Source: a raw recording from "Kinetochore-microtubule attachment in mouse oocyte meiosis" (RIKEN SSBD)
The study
The authors ask how the stability of kinetochore-microtubule attachments is regulated in space and time during meiosis I in mouse oocytes, including how it relates to stretching of the bivalents (paired homologous chromosomes) and to kinetochore phosphorylation.

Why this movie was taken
It is one of several recordings of oocytes expressing the same two markers, collected to image inner and outer kinetochores over meiosis; the folder name says the first 5 h of meiosis I. Left: fluorescence, with Hec1-mEGFP (outer kinetochore) green and tdTomato-CENP-C (inner kinetochore) magenta. Right: transmitted light, middle plane only. No drug or other treatment is stated; "Nuf" in the file name is unexplained. Fluorescence is a maximum projection of 17 confocal planes 1.5 µm apart, so depth is lost and overlapping objects may merge. Field 27 µm, 0.060 µm per pixel. There are 13 frames, about 19.5 min apart, from 0 to 233.7 min; time zero is the first frame, whose stage is not recorded. Three frames are missing and black. Whole-field jumps are probably re-centring. Images are smoothed, gamma 0.8, with fixed contrast per channel; weak signal may be background, and bleaching is uncorrected.

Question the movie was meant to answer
Where are the inner and outer kinetochore markers over the recorded part of meiosis I, and do their arrangement and spacing change over time? (Inferred from the markers and folder name.)

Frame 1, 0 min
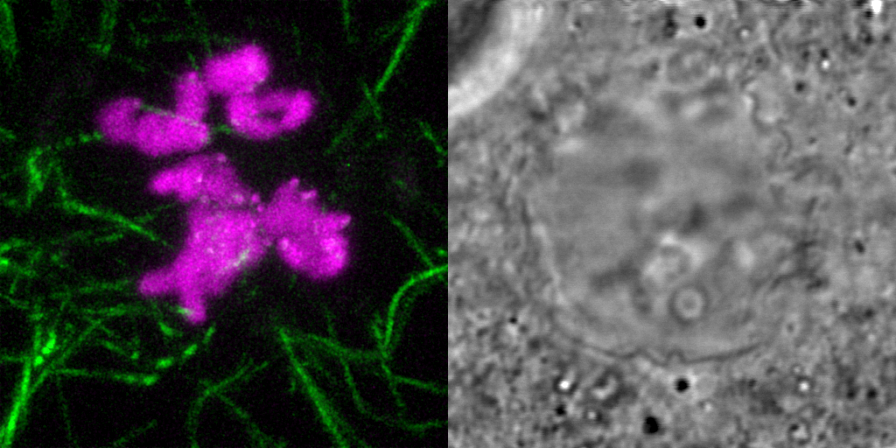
This is a mouse oocyte entering meiosis I, when each pair of homologous chromosomes, held together by crossovers as a bivalent, must attach to opposite spindle poles. CENP-C anchors the inner kinetochore to centromeric chromatin, and Hec1, in the outer NDC80 complex, binds microtubules. Mouse oocytes lack centrioles, so microtubules must organise a bipolar spindle around the chromosomes over hours. The recording can follow kinetochore positions and perhaps bivalent stretching as attachments form.

The oocyte is probably just past nuclear envelope breakdown. The organelle-poor nuclear territory persists, but its border is wrinkled and no large nucleolus is visible in the plane shown. The bivalents are condensed, some clumped and one ring-shaped, with no alignment. Long fibres resembling cytoplasmic microtubules surround this territory; a few cross or overlie the chromosomes, and there is no spindle.

Neither marker is confined to kinetochores. CENP-C fills whole bivalents, with only a few brighter dots that may be centromeres. In sibling oocytes of this dataset, CENP-C sits only in small nuclear spots before breakdown and floods the chromatin within about 20–40 min of it, so nuclear and cytoplasmic CENP-C probably load onto condensed chromosomes at this transition. Hec1 marks the fibres most strongly, as expected if excess NDC80 protein coats microtubules, and only weak Hec1 dots lie on the chromosomes. A dim Hec1 haze also occupies the nuclear territory; it is excluded from the intact nucleus in siblings, so it probably entered at breakdown. Inner-to-outer kinetochore spacing cannot be read here.

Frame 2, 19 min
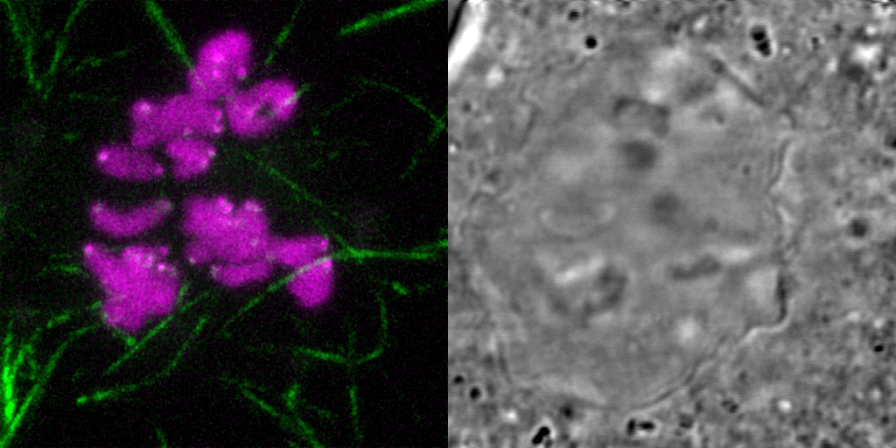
The bivalents are becoming individually distinguishable while the oocyte still lacks a spindle. Several that were clumped now lie apart, including a crescent-shaped one with a bright spot at each end. Ongoing condensation and loosening of chromosome contacts probably contribute, although rotation of the group could also separate overlapping bivalents in projection.

The end spots are where kinetochores would be expected, because mouse centromeres lie near chromosome ends. About half of the brighter CENP-C spots now carry Hec1 signal above that of the surrounding chromatin, which fits outer kinetochores that contain or are gaining Hec1. The diffuse CENP-C on chromatin has already dimmed by about a fifth, so its peak was brief. Chromatin is still too bright, and Hec1 too faint, for inner-to-outer spacing to be measured.

The wrinkled envelope remnant persists around organelle-poor nucleoplasm. Long, probably microtubular fibres have rearranged, and a few extend over this territory, one crossing a bivalent. In projection, that crossing cannot show attachment. The bivalents show no common alignment, so bipolar tension is unlikely yet.

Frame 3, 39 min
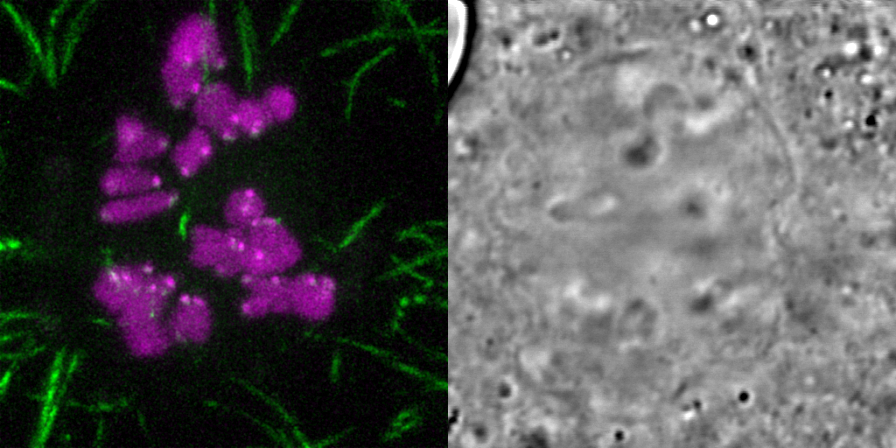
The bivalents continue to individualise and compact while the oocyte still lacks a spindle. More now have clear outlines, and the earlier crescent is probably the straighter rod now lying beside a neighbour. Condensation could straighten it, as could rotation in projection. Spindle tension is unlikely, since no fibres visibly run between its ends and opposing poles.

CENP-C spots stand out better because the diffuse chromatin signal is falling while centromeric CENP-C persists. Chromatin signal is down by about 40% since the first frame, yet the spots rise further above it. Bleaching alone should dim both together, so selective loss from chromosome arms is the likelier cause. Hec1 now marks most CENP-C spots, over 80% of the clearest ones, so outer kinetochores carrying Hec1 have become plain over the last 40 min. This may be Hec1 recruitment or simply easier detection against dimmer chromatin. The offsets between the two markers are too small and projection-dependent to measure spacing.

Long Hec1-marked fibres now lie mainly outside the chromosome territory, so those that crossed it have moved or disassembled. One short, bright rod remains among the bivalents, perhaps a microtubule bundle or Hec1 aggregate, without demonstrable attachment. The nuclear border is fainter and less wrinkled, probably because envelope remnants are dispersing, although a focus change is possible.

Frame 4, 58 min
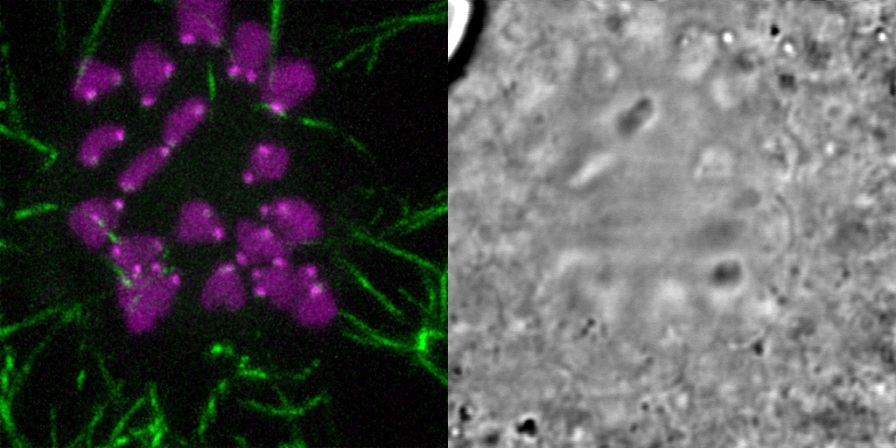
The bivalents have largely individualised and now lie around an open centre. Many turn their paired CENP-C spots inward, with the chromosome arms outward. In other mouse oocytes, microtubules first form an apolar, ball-shaped spindle (PMC12214816) and chromosomes travel along its surface (PMC12457643). A similar arrangement may be starting here. A dim, nearly round Hec1 haze does fill the territory inside and between the bivalents, but it has been there since the first frame and could be soluble Hec1 as easily as fine microtubules, so forces on the kinetochores remain a guess. Decondensed contacts releasing, or rotation in projection, could also contribute.

Nearly all the clear CENP-C spots now carry a compact Hec1 spot, so inner and outer kinetochore proteins are together at the centromeres. Two rods meet end to end at their spots, probably as separate bivalents touching or overlapping, so this is not evidence of stretching.

One Hec1-marked fibre meets a CENP-C spot on a peripheral bivalent, and another runs across a cluster. These are candidate contacts, but projection cannot establish attachment. Outside, some fibres now converge on a focus, perhaps a microtubule-organising centre. The nuclear border has mostly faded, yet the organelle-poor territory persists and there is no bipolar spindle.

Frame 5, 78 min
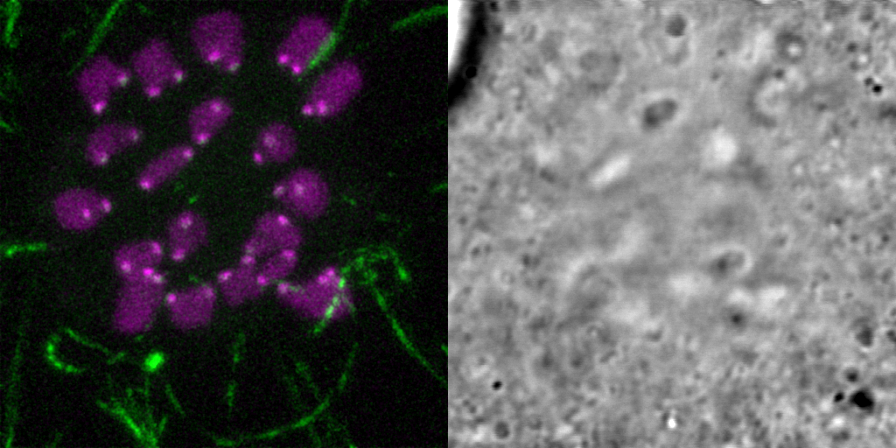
The bivalents are becoming better separated and settling into a ring, still without a bipolar spindle. Roughly 19 can be told apart, close to the 20 expected in mouse, and several at the edge have moved outward. Most paired CENP-C spots around the ring still face the open centre, so a single projected rotation is a less likely explanation. The centre holds only a few short Hec1 flecks, plus the dim, nearly round Hec1 haze that fills the whole territory. That haze would suit an apolar mass of fine microtubules, but no filaments are resolved in it. Loosening contacts or forces from such unseen microtubules could spread the bivalents.

The two rods that met end to end now have a gap, confirming separate bivalents. One still has a spot at each end, at nearly unchanged spacing of about 3.1 µm, so no bipolar stretching is evident.

The fibre that met a peripheral bivalent's CENP-C spot is gone, so no lasting attachment was shown; other fibres now overlie different peripheral bivalents. Fibres outside have rearranged and look sparser, probably through microtubule turnover. Hec1 overlaps most CENP-C spots, but still without measurable spacing.

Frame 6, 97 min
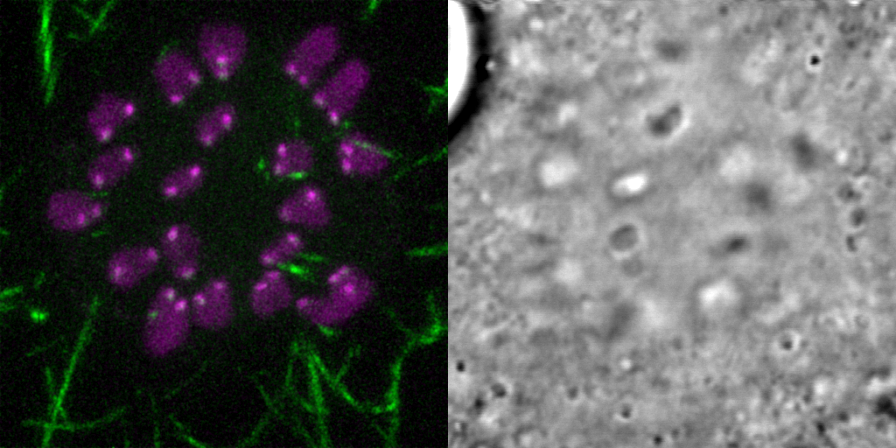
The oocyte is holding its bivalents in a ring without bipolar spindle tension, while short fibres become more evident beside some of them. The last crowded group has opened, leaving 19 or 20 separable bivalents, consistent with the full mouse set. Most paired CENP-C spots still face the open centre, so the arrangement has lasted despite only slight shifts.

The rod with a spot at each end has drawn its spots closer, from about 3 to 2 µm. Compaction or tilt in projection could explain this; it is not the stretching expected from opposed pulling.

The Hec1-marked fibres that overlay two peripheral bivalents at 78 min are gone, arguing against lasting attachment there. New short, bright fibres lie near CENP-C spots on other bivalents. These are probably small microtubule bundles, perhaps nucleated near chromatin, but could be overlying fibres, and none shows a secure end-on contact. Outside, curled fibres have given way to straighter ones, some converging. Faint Hec1 still overlaps several CENP-C spots, without readable inner-to-outer spacing.

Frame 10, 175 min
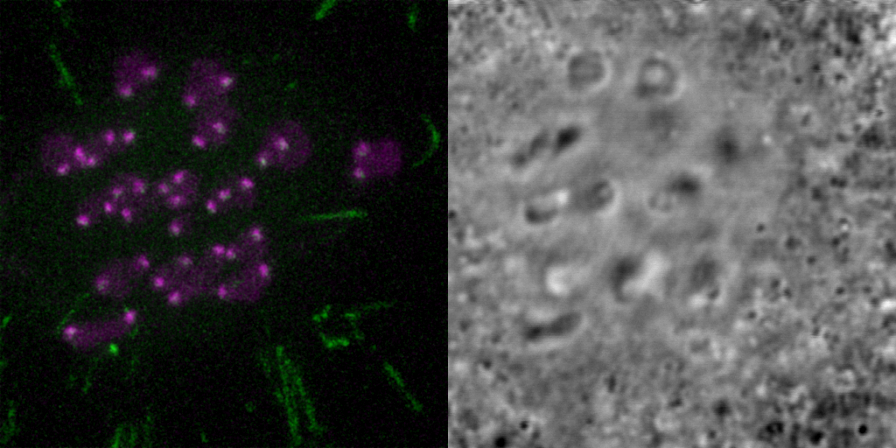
The oocyte has drawn its bivalents out of the ring, and bipolar spindle assembly is probably under way. The formerly open centre is now occupied. The dim Hec1 haze, nearly round at 97 min, now fills an elongated body about 22 by 16 µm around the cluster, probably the outline of an organelle-free spindle, although soluble Hec1 in that space would look the same. Its timing, about 3 h or a little more after nuclear envelope breakdown, fits other mouse oocytes, which reach a stable bipolar spindle at 3.4 ± 1.3 h (PMC7253481). No focused poles or metaphase plate are visible. The 78 min gap hides the route and speed of this change.

The bivalents whose CENP-C spots can be paired without doubt already share a slanted axis, and the haze is elongated along the same axis. One elongated bivalent has a spot near each end, about 3.7 µm apart. Opposed microtubule pulling could produce both. The elongation alone is weaker evidence, since an apparently unpulled rod reached about 3 µm earlier. A bivalent left to one side, about 11 µm from the group's centre, keeps both spots facing the group and its spot axis well off the common one, so its attachment is doubtful.

Fibres outside are sparser, perhaps as tubulin shifts toward the chromosomes. Chromatin signal has dimmed much more than the CENP-C spots, which favours loss of diffuse CENP-C over bleaching. Hec1 overlaps CENP-C spots, still without readable spacing.

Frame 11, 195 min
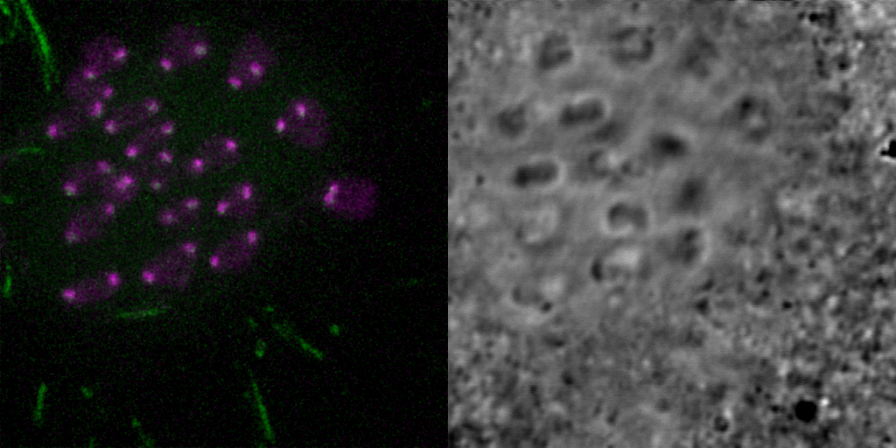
The oocyte is holding its bivalents on the common axis, now readable right across the cluster. The axis has not turned since 175 min, so this is a persisting organisation and not a chance coincidence of tilts. Microtubules pulling homologous kinetochores towards opposite sides probably set it. The Hec1 haze keeps its elongated outline, about 22 by 16 µm, along the same axis, as expected of a bipolarising spindle, but no poles are resolved.

The bivalents remain spread along this axis as well as across it, so the oocyte has no metaphase plate. Spacing gives weaker evidence of tension: most pairs are about 1.8–2.8 µm apart, none exceeds 3 µm, and the elongated bivalent at the edge has probably shortened from about 3.7 to 2.8 µm, so its earlier length was not sustained stretch.

The outlying bivalent still turns both spots towards the group. Its spots are close together in projection and off the common axis, which leaves its biorientation in doubt. Hec1-marked cytoplasmic fibres have become sparser. Hec1-to-CENP-C spacing remains unreadable.

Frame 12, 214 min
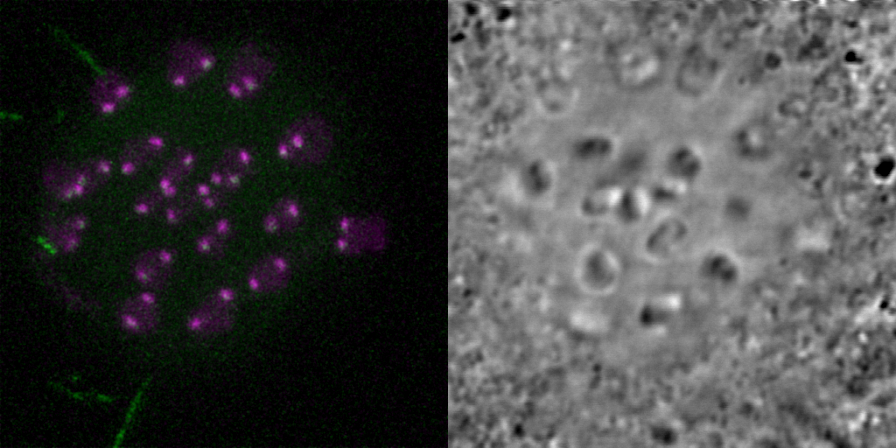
The oocyte is keeping its bivalents on roughly parallel axes, but the paired CENP-C spots now lie closer, about 1.3–2.0 µm apart instead of 1.8–2.8, and their common axis has turned by about 11°. The elongated Hec1 haze has turned the same way and looks rounder, about 20 by 17 µm instead of 22 by 16. When the bivalents and the body around them shorten and turn together, the simplest reading is that one framework, probably the forming spindle, has rotated and partly tipped into depth, foreshortening the pairs. Weaker pulling, unstable attachments or a spindle that briefly lost elongation could also shorten them, and this projection cannot separate these causes.

Bivalents still fill the centre and surround it, so no metaphase plate has formed. Several at the edge keep paired spots towards the group and arms outward, yet most of their spot axes lie close to the common one. Bioriented bivalents on a spindle surface can look like this, as in a sibling oocyte at about 5 h, so the inward-facing spots are not evidence against biorientation. The outlying bivalent differs, with its spot axis about 40° off the common one.

The haze has no focused poles and matches the organelle-poor territory, so it may be soluble Hec1 filling the spindle space or Hec1 on fine microtubules. One cytoplasmic fibre reaches an edge bivalent's arms, not its CENP-C spots.

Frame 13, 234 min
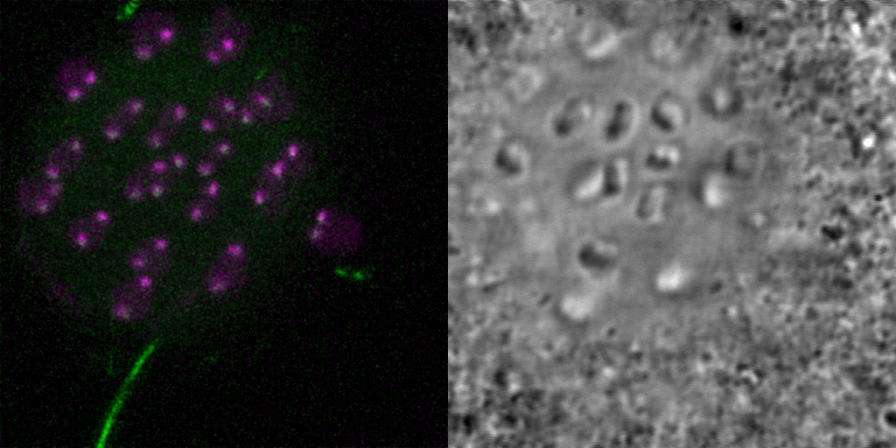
The oocyte keeps the common orientation of its bivalents but is still not stretching them or gathering them onto a plate. Paired CENP-C spots lie on nearly parallel axes across the group, including the centre, where crowded bivalents have separated. The common axis has turned by about another 7°, and bivalent positions fit a turn of the whole group by roughly 10° in the same direction, with the Hec1 haze turning too. This looks like rotation of the whole forming spindle, more than bivalents reorienting one by one.

Spacing stays mostly at 1.5–2.2 µm. The haze is still less elongated than at 195 min, about 21 by 17 µm, so the spindle may remain tipped in depth and keep the pairs foreshortened. Weak or unstable attachments remain an alternative. In other mouse oocytes lateral attachments dominate during bipolarisation and end-on ones develop by anaphase (PMC7253481), and spindle elongation then stretches bivalents (PMC12457643), so limited stretch would be normal at about 4 h.

The outlying bivalent still turns both spots toward the group and its axis did not follow the group's turn, leaving its biorientation doubtful. The fibre that touched an edge bivalent's arms no longer reaches them, while a long cytoplasmic fibre stops short of any CENP-C spot. The haze shows no focused poles, and inner-to-outer spacing is unreadable.

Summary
In meiosis I, each bivalent must turn its two homologous kinetochore pairs toward opposite spindle poles. Mouse oocytes lack centrioles, so microtubules build bipolarity over hours, and attachments form and are corrected along the way.

At 0 min the oocyte was probably just after nuclear envelope breakdown, with clumped bivalents in an organelle-poor territory bordered by a wrinkled remnant. From 19 to 58 min the bivalents individualised and compacted, CENP-C spots emerged from the chromatin signal with Hec1 on most of them, and the border mostly faded. From 58 to 97 min the bivalents formed a ring, most turning paired spots toward its open centre; 19 or 20 were separable by 97 min.

After a gap, bivalents occupied the centre at 175 min and already shared one axis, along which the Hec1-filled territory had become elongated, from nearly round to about 22 by 16 µm. This is probably a bipolarising spindle, at a time that fits other mouse oocytes (PMC7253481). The axis held at 195 min and then turned by about 18° by 234 min, with the territory turning too. Focused poles, a metaphase plate, sustained stretching and anaphase did not appear. Spacing was mostly 1.8–2.8 µm at 195 min and 1.5–2.2 µm at 234 min, perhaps because the spindle tipped into depth.

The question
The movie answers this partly. CENP-C first filled whole bivalents (0 min), then stood out as spots (39 min onward), paired inward around a ring (97 min) and along a shared axis (175–234 min). Spots on homologues did not separate progressively, so stretching was not shown. Hec1 was clear at most CENP-C spots from 39 min onward, but its strongest signal marked fibres outside the chromosomes, and a dim haze filled the territory from the start. Sibling oocytes confirm that the two markers do label kinetochores. Inner-to-outer spacing is unreadable: even averaged over many pairs from 58 min onward, Hec1 lay only a few hundredths of a micrometre outward of CENP-C, not distinguishable from zero. The 97–175 min gap hides the main rearrangement.

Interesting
First, Hec1-marked fibres thinned from about 8% of the surrounding cytoplasm (0 min) to under 1% (234 min), without an equally bright spindle appearing. The same loss occurs in sibling oocytes, so re-centring is not the main cause. They may be microtubules coated by excess Hec1, or Hec1 polymers. I am confident of the loss, but unsure of their identity. Tubulin co-imaging, brief nocodazole or cold treatment, and lower Hec1 expression would test this.

Second, one bivalent stayed apart, about 9–11 µm from the group's centre at the edge of the territory, with both spots facing the group and off the common axis (175–234 min). It may have lacked biorientation, attached to one side or unattached. Confidence is low to moderate, because bivalents on the outside of a bipolar spindle in a sibling oocyte also keep both spots on their inner side. Cold-stable microtubule staining and longer, faster imaging would show its attachment and fate.

Third, CENP-C chromatin signal fell about six-fold while its spots persisted. In sibling oocytes it appears on chromatin only at nuclear envelope breakdown and then fades in the same way, and in a densely imaged oocyte bleaching dimmed spots and chromatin equally. Diffuse CENP-C therefore probably dissociates while centromeric CENP-C is retained. Confidence is moderate, since changing compaction and exchange at centromeres could contribute. Photobleaching recovery and endogenous CENP-C staining would test it.

